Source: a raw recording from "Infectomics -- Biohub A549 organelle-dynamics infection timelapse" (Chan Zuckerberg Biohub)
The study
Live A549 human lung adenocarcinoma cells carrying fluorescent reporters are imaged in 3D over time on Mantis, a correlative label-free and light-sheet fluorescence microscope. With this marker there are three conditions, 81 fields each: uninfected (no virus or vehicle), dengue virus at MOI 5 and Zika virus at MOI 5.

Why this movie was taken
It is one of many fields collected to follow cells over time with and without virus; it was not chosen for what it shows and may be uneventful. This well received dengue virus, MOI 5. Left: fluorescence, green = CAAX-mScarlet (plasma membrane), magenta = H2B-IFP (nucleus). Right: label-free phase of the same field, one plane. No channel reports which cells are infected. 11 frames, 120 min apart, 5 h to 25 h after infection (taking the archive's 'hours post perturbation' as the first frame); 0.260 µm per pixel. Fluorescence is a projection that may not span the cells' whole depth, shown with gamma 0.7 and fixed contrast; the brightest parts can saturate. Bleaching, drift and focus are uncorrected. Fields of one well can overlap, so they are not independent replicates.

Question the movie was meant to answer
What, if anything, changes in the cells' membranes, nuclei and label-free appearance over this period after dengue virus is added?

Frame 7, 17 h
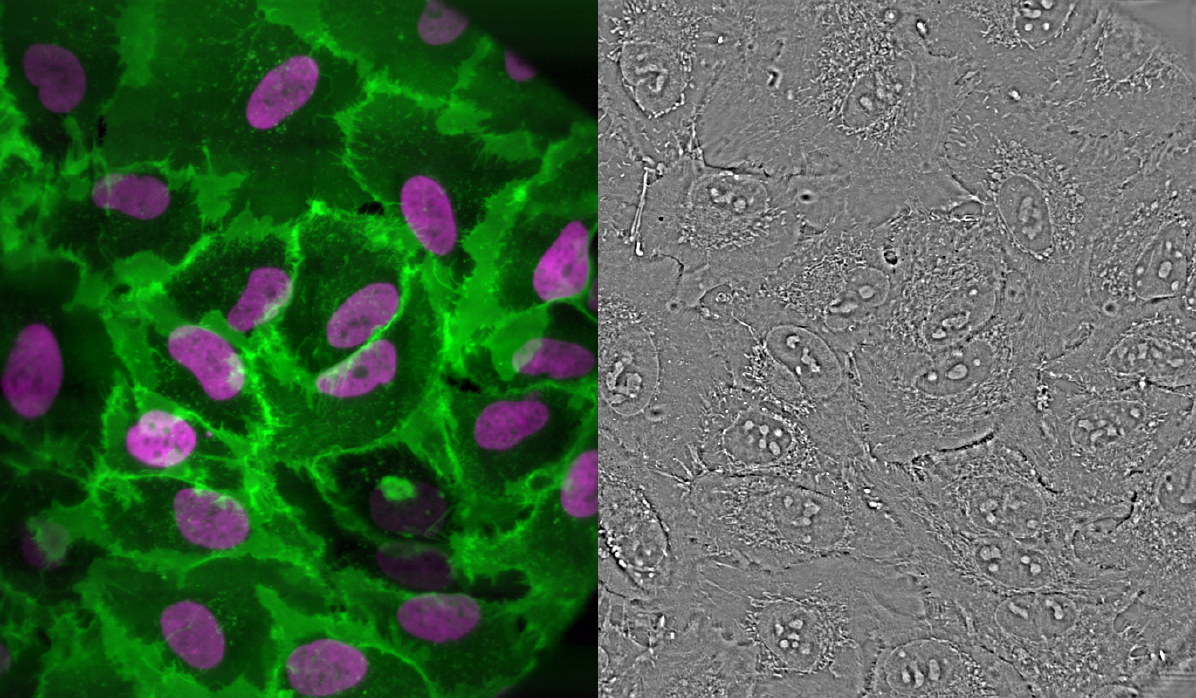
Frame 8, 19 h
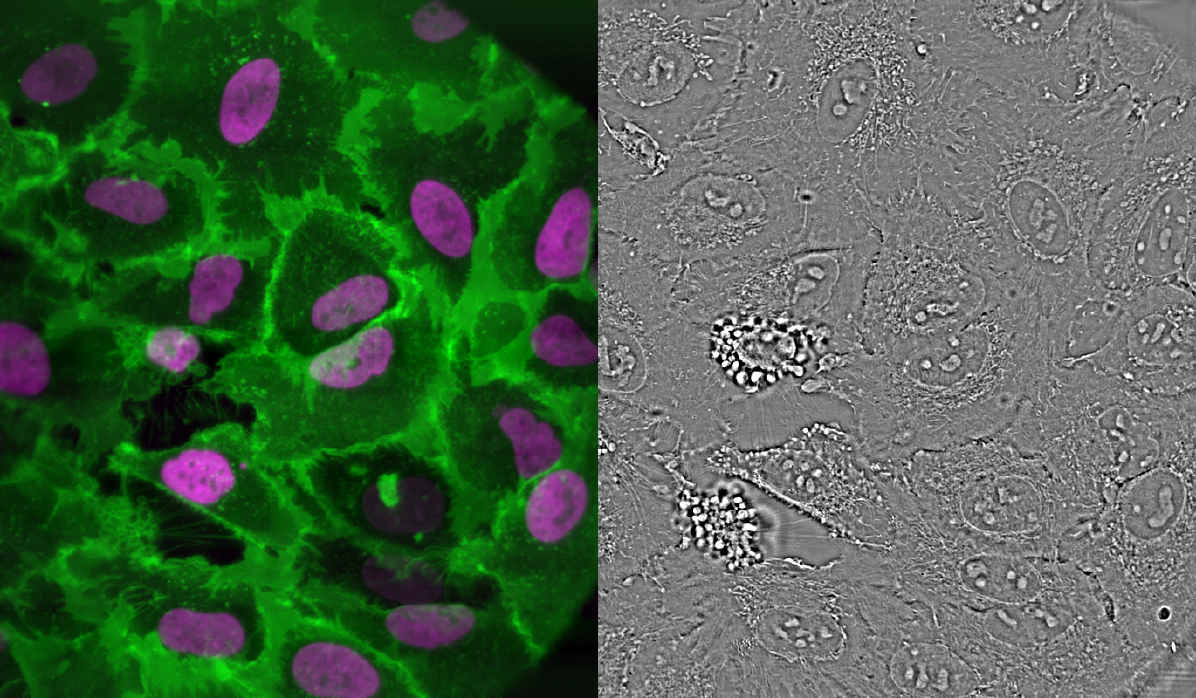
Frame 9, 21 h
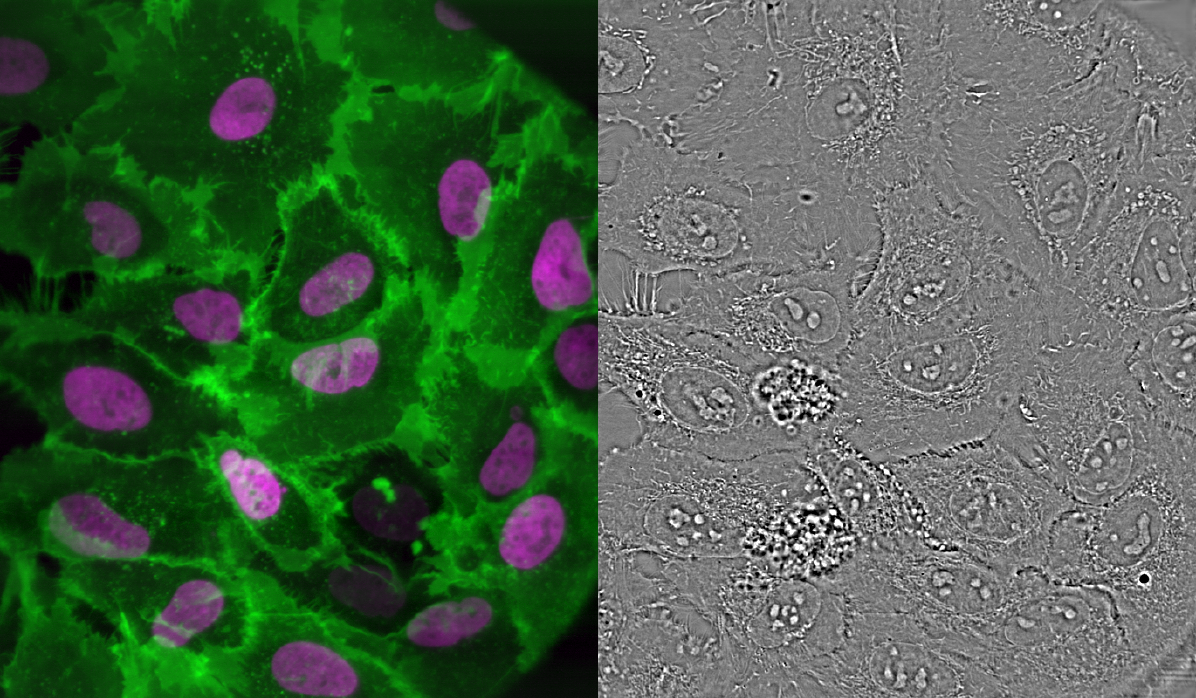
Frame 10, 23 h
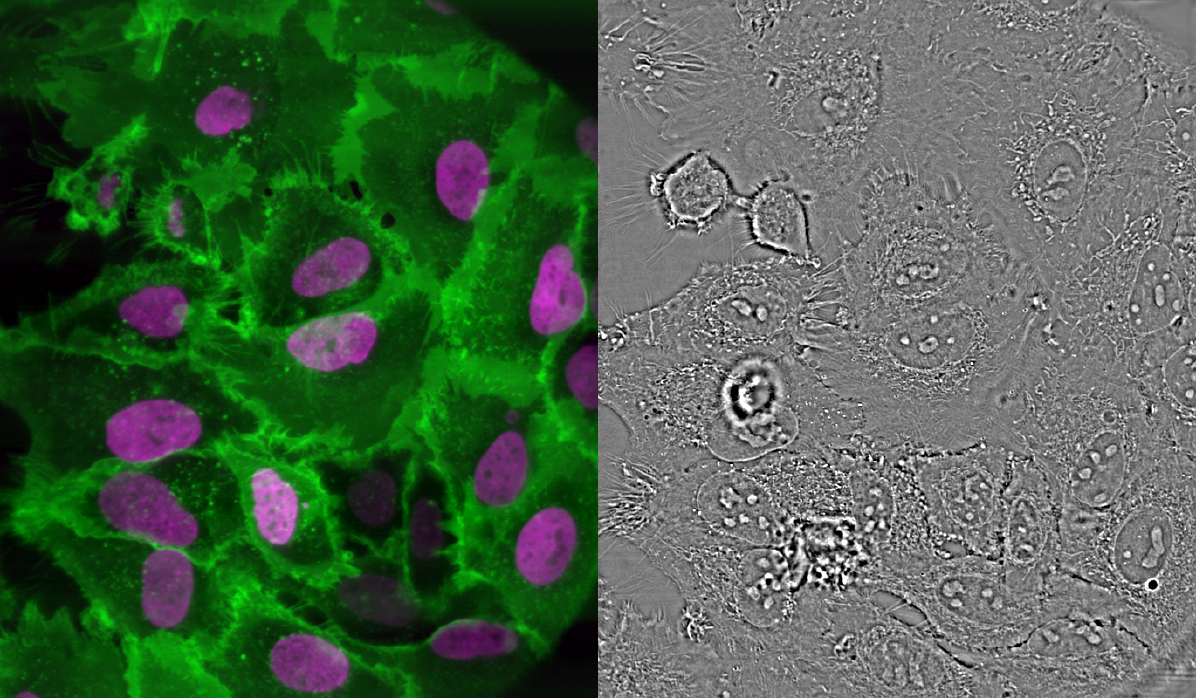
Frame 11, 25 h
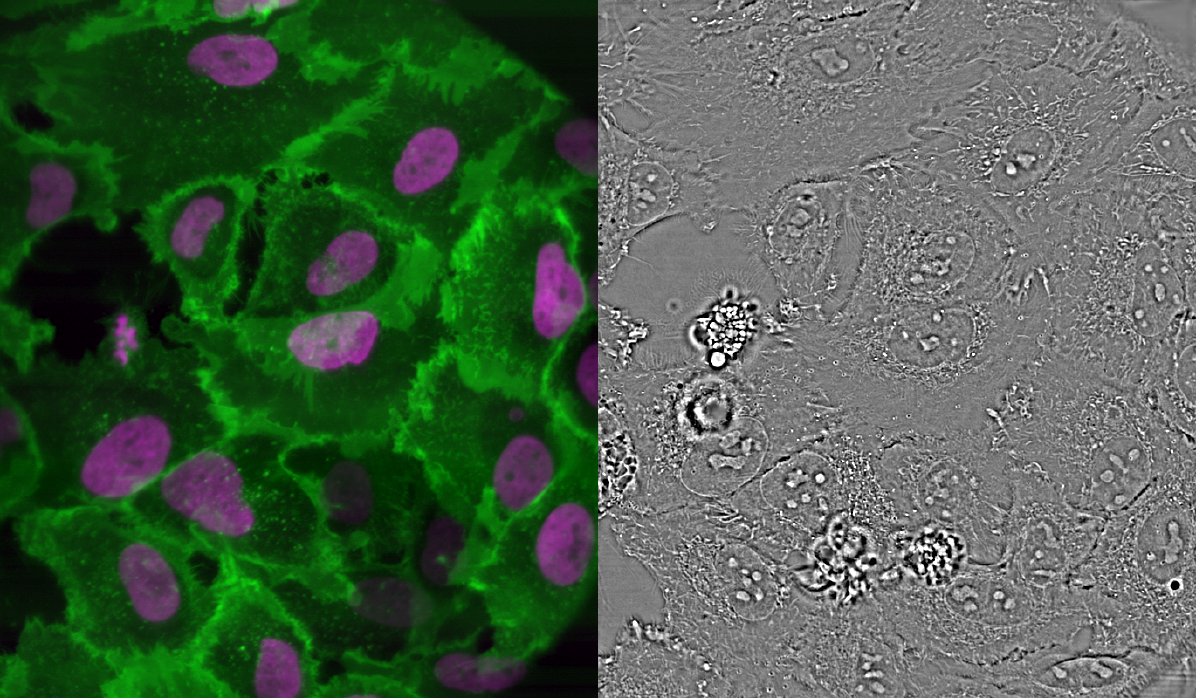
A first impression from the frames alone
Collapses are confined to four adjoining cells, two of them in the same 2 h interval. Seen: between 17 and 19 h two cells on opposite sides of the H2B-bright cell collapse. By 25 h the H2B-bright cell is missing, and the wedge-nucleus cell next to the upper corpse has become a ragged H2B clump. Cells to the right, including the paired nuclei, stay spread. Inference: the risk may be shared locally, through a focus of productive infection, a toxic or cytokine signal, traction from a neighbour's collapse, or common lineage. Four cells in one field cannot exclude chance, and the fourth event may be mitosis. Two deaths in one interval suggest a common trigger more than slow cell-to-cell virus spread.

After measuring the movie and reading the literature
Neighbouring cells collapse together, chance not excluded
In one of three dengue-exposed fields examined, three and possibly four of 23 cells, all near one another, collapsed between 17 and 25 hours, but the two other fields showed no significant grouping, so a local trigger is not shown.

First, what could not be tested. No channel reports infection or caspase activity, and only 3 dengue and 3 uninfected fields were examined, one well each. The clustering test in other fields came out against the claim: 0 of 2 significant, though with only two and three scored deaths.

What is seen. Up to 17 h this field is a calm sheet. By 19 h two cells, on opposite sides of an H2B-bright cell, have retracted into blebbing granular balls; an automatic phase measure finds none in frames 5-7 and two in frame 8. By 25 h the H2B-bright nucleus, steady at 163-171 through 23 h, is gone and another granular ball lies nearby; its death is inferred. The wedge-nucleus cell is now a blebbing ball with a beaded H2B bar, probably a dying nucleus. An uninfected cell that looked as granular proved to be dividing, and this movie ends too soon to decide. So: two clear collapses, one inferred, one doubtful, of 23 segmented nuclei.

Is it clustered? Within this field the four averaged 36 µm apart at 17 h against 87 µm for random quadruples (p about 0.001; about 0.003 for three). But the group was chosen after seeing it, each simultaneous pair alone is ordinary (p 0.11, 0.32), and a left-edge granular body at 25 h makes 'confined' insecure. Two deaths sharing an interval means little: four deaths over four intervals do so 91% of the time.

Does it repeat? Both other dengue fields lose cells. In one, two deaths in the same interval lay 114 µm apart (p 0.70); in the other, three gave p 0.88, though two of them were 38 µm apart in different intervals. In three uninfected fields I found divisions and debris but no convincing death. Those fields are denser, and one dengue field holds a granular body from 5 h, so a dengue cause remains an inference.

Could the display make it? The fluorescence projection may not span the cells' depth and phase is one plane, so a lifted cell can lose its nucleus from view; that matters for the H2B-bright and lower cells. Sampling every 2 h hides order, and the field border hides deaths outside. Projection cannot make the first two phase balls.

Why? A shared local signal or contact is possible, but 3 incoming cells under or beside corpses survive to 25 h. Shared lineage of all four is contradicted by tracking. Best reading: independent deaths, grouped by chance (about 60%).

Known? The record has no paper. The nearest paper opened reports interferon-β-driven bystander death with La Crosse virus; a distance map for dengue would be new but is not established here.

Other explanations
1) Local shared risk (infection patch, secreted signal): about 20%. For: post hoc p 0.001-0.005. Against: 0 of 2 other dengue fields significant (weak tests); the paired nuclei nearby stay spread; MOI 5 makes one small focus less expected. Untested: no antigen or cytokine readout.
2) Contact or traction from a neighbour's collapse: about 10%. For: the lower corpse lay beside or over the H2B-bright cell at 21-23 h before it vanished at 25 h; the 38 µm sequential pair in 002003. Against: by eye, 3 cells that moved in under or beside corpses survive to 25 h; the first pair falls in one 2 h interval, so order is unresolved.
3) Imaging damage or crowding: about 8%. Against: no clear death in 3 denser controls imaged the same way.
4) Common lineage of all four: about 2%. By-eye tracking at 2 h: the H2B-bright cell enters from the left by 7 h, the wedge cell comes from a division at upper right between 5 and 7 h, the other two begin in the lower-left clump and could be siblings.
Separately, wedge event as mitosis, leaving three: about 30%. For: control blebbing division and plate-like bar. Against: beaded uneven bar, large blisters, and the division in this field at 23 h is smooth-sided. The movie ends.

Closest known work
Nearest opened: PMC7150866 (keyword passages). La Crosse virus in HaCaT keratinocytes; IFN-β- and caspase-dependent death of non-infected bystanders, shown with medium transfer and staining. Same: infected cultures can kill neighbours through a secreted signal. Differs: other virus and cell, 48 h, no map of distances between deaths. What would be left as new here is only a measured short-range grouping of deaths in one dengue field, which is not established.
Abstracts only, not opened: PMC11472926, Drosophila epidermis switches from isolated to clustered apoptosis; same clustering, no virus. PMC4578671, inference of neighbour effects on cell-state transitions in time-lapse, noting large samples are needed; same question, a method. PMC6303304, sister-cell correlations after drug; lineage as a source of correlated death, no virus. PMC5156923, hepatitis C virus causes death in infected and bystander hepatoma cells; same virus family, abstract gives no neighbour distances. PMC3966871 and PMC3360353, dengue in A549; abstracts give no spatial map of deaths.

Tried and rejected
A local-standard-deviation corpse detector was rejected: ordinary organelle texture triggered it in every frame. A stricter saturated-pixel detector worked on visible corpses but also fired on blebbing mitosis and debris, so blobs were checked by eye. Common lineage of all four rejected. Synchrony as evidence rejected. The drift estimate in a check was cut off in the output and is not used; cells were matched by eye. In a check, collapses at the left, top and bottom edges of 006000 and an upper-left collapse in 002003 were not assigned to a nucleus and are not in the test; multilobed nuclei were segmented as several objects; one 002003 nucleus was matched to a point 25 px from my estimate and its frame-7 layout was used for deaths at several times. In the main field one overlaid dark nucleus is fragmentary, and edge nuclei are included unless stated.

